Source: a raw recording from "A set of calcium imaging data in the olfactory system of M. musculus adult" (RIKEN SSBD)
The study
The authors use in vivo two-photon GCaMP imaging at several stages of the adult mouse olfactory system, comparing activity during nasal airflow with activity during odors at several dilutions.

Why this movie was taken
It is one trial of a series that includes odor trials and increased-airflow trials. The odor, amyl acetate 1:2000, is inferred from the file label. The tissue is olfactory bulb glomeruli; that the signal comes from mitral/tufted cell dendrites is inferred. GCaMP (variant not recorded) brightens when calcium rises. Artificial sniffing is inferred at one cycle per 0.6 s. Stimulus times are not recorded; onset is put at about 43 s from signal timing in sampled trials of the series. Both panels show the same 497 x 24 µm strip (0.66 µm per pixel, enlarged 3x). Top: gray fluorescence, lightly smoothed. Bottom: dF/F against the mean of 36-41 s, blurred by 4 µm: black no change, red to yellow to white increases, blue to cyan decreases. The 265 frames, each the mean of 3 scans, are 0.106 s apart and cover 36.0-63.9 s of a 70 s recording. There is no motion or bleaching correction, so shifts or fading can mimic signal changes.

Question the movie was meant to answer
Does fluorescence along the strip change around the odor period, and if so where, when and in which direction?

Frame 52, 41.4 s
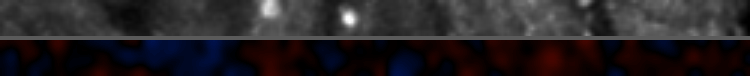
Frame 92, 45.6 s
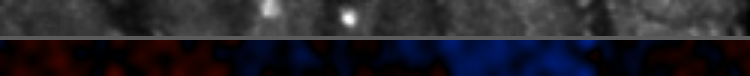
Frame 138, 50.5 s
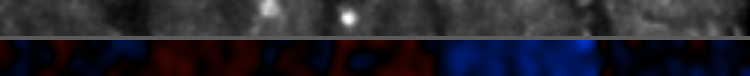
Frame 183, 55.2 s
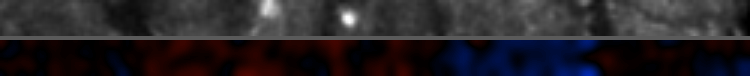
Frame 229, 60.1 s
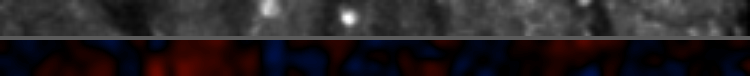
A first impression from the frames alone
The glomerulus most strongly driven by airflow is suppressed for about 12 s with no obvious adaptation. Seen: this stretch has the clearest 0.6 s rhythm before odor. It drops at about 43.4-43.5 s, averages about 15% low and returns by 56.4 s. Notes: the companion increased-airflow trial brightens the same glomerulus by up to about 40%, so odor and airflow act with opposite sign here. Inference: the odor may inhibit the airflow-sensitive receptor neurons, or interneurons may hold the axons or dendrites down. Sustained suppression beside rapidly shrinking excitation is the unusual part. The odor identity and timing, and the dendritic source of the signal, are inferred, and this is a single trial.

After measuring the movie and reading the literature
Odor holds one airflow-driven glomerulus down for 12 s
In one mouse olfactory bulb trial, one cluster of nerve endings that pulses with each artificial sniff, and brightens when airflow rises, became about 14% dimmer for the roughly 12 seconds a smell was probably present; the rest of the imaged strip did not, and the cluster kept pulsing more weakly.

This is one glomerulus in one odor trial of one mouse. The tests that would assign a cause (blank valve, flow trace, repeats, separate imaging of axons) cannot be run on these files.

A glomerulus receives the axons of sensory neurons sharing one receptor, and many are active before odor arrives because sniffing pushes air over the nose. One glomerulus here pulses at the artificial sniff rate more strongly than anything else in view (amplitude 0.074 dF/F at 1.66 Hz). Around 43.4-43.5 s it misses a pulse and drops. It stays about 14% below rest until 55.7-56.4 s.

The drop is seen, not inferred. All 19 sniff cycles are low; 27 of 27 column bins inside the glomerulus fall and 0 of 104 outside do. Its size depends on display processing (-0.11 to -0.15), but scan averaging, smoothing, motion or bleaching would not make a reversible step confined to one glomerulus.

The glomerulus is not silenced: pulses continue at about 63% size on a lower floor. Depth is nearly constant, with perhaps 15% relief late. The one clearly odor-excited region peaks at 43.6 s and fades by about 49 s.

With more airflow the sign is opposite, up to +40% and averaging +10%. A fall in nasal flow is unlikely: it predicts clear drops in four other flow-responsive regions, and none shows one. Those regions also limit the claim, since odor did not suppress airflow-driven activity in general. One of them rises more than this glomerulus in the sustained airflow response.

I favour reduced ongoing excitation of this glomerulus. Suppressed mitral/tufted calcium usually accompanies suppressed glutamate input, and ongoing activity lets glomeruli signal by decreases. Against this, such suppression was rare under anesthesia, and neighbours dip briefly at odor onset, as shared inhibition might cause. Excitation at the left edge and the fall begin in the same frame, which cannot separate a receptor effect from a fast circuit. Inhibition from other glomeruli, some perhaps outside the strip, remains a serious rival.

The nearest paper I opened, PMC8059884, already shows odor-suppressed mitral/tufted glomeruli. What remains is one example pairing airflow excitation with lasting odor suppression in the same glomerulus. The likely source, Iwata and colleagues 2017, could not be read and may plot it. I rate this as a clear new example of a known kind.

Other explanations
1. Interglomerular or feed-forward inhibition, about 30%. For: L0 excitation starts in the same frame as the fall; D and L1 dip briefly; PMC11908152 reports suppression scaling with excitation in mitral/tufted glomeruli. Against: L0 excitation fades while G stays down. Weak, because excited glomeruli may lie outside the strip. Not separable here.

2. Fall in nasal airflow, about 4%. Scaling each region's airflow response to G's fall predicts odor steps of -0.077 (L1), -0.166 (D), -0.075 (soma A), -0.096 (M). Observed: +0.026, +0.014, -0.009, -0.013. 4 of 4 disagree; odor excitation could mask part of this in some. Their rhythms persist (M 0.036 to 0.031, D 0.041 to 0.032, L1 0.028 to 0.041), though D falls by about a fifth and M by about a tenth.

3. Valve or mechanical effect not due to odor, about 5%. Needs a blank trial, which is missing.

4. Blood-volume, pH or other calcium-independent dimming, about 3%. Against: onset and offset within about one sniff cycle, pulse amplitude also falls. No reference channel.

5. Movement, focus, bleaching or processing, about 3%. Against: shifts at most 0.07 um, reversal, sharp glomerular edges, robust to gamma and offset.

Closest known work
NEAREST OPENED: PMC8059884 (passages), glutamate and calcium imaging in mitral/tufted dendrites. Same: odor pushes glomerular calcium below baseline, usually with suppressed glutamate input. Differs: 3-4 s odor, no raised-airflow contrast in the passages read. Left as new: one example in which the same glomerulus is excited by raised airflow and held down about 12 s during odor with little adaptation.

PMC11908152 (opened): mitral/tufted glomeruli, awake, including isoamyl acetate. Same: some glomeruli are purely suppressed beside excited ones, consistent across single trials. Differs: no airflow test in the passages read.

PMC6597857 (passages): artificial inhalation with GCaMP; inhalation-linked suppression uncommon and easier to see with ongoing activity; cites about a third of mitral/tufted cells as odor-suppressed. Differs: 0.25 Hz inhalation, single cells.

PMC13116878 (passages): basal glomerular activity depends partly on airflow and permits graded decreases to odor ('Inhibited-glomeruli'). Same idea. Differs: awake, ratiometric, no sniff-resolved suppression in the passages read.

PMC7335155 (passages): sensory-neuron antagonism; inhibitory responses easier to detect in glomeruli than cell bodies. Differs: mixtures, axons.

PMC7378796 (passages): sniff locking of inputs and outputs. PMC5719977 (passages): 28% of mitral cells did not adapt to continuous odor; excitatory responses.

Not opened: Inagaki 2020 and Iwata 2017 (seen only as citations). Xu 2020 was refused.

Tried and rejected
That suppression follows sniff sensitivity in general: r=-0.84 over all columns, but -0.08 outside G, and 0 of 33 airflow-responsive bins outside G fall. Rejected.

An odor-specific phase shift: the lag in G is about 30 degrees with odor and 20-28 degrees with raised air, and other regions lag too. Rejected as odor-specific.

'Most strongly driven by airflow': true for resting rhythm, but with raised airflow region D has a larger sustained rise (+0.148 against +0.099). Only partly true.

Complete absence of adaptation: late cycles are slightly shallower (post hoc p=0.005; slope p=0.12). Not established either way.

Flow drop: 4 of 4 predicted steps fail. Motion, repeated frames, saturation, gamma, offset: none explains the drop.

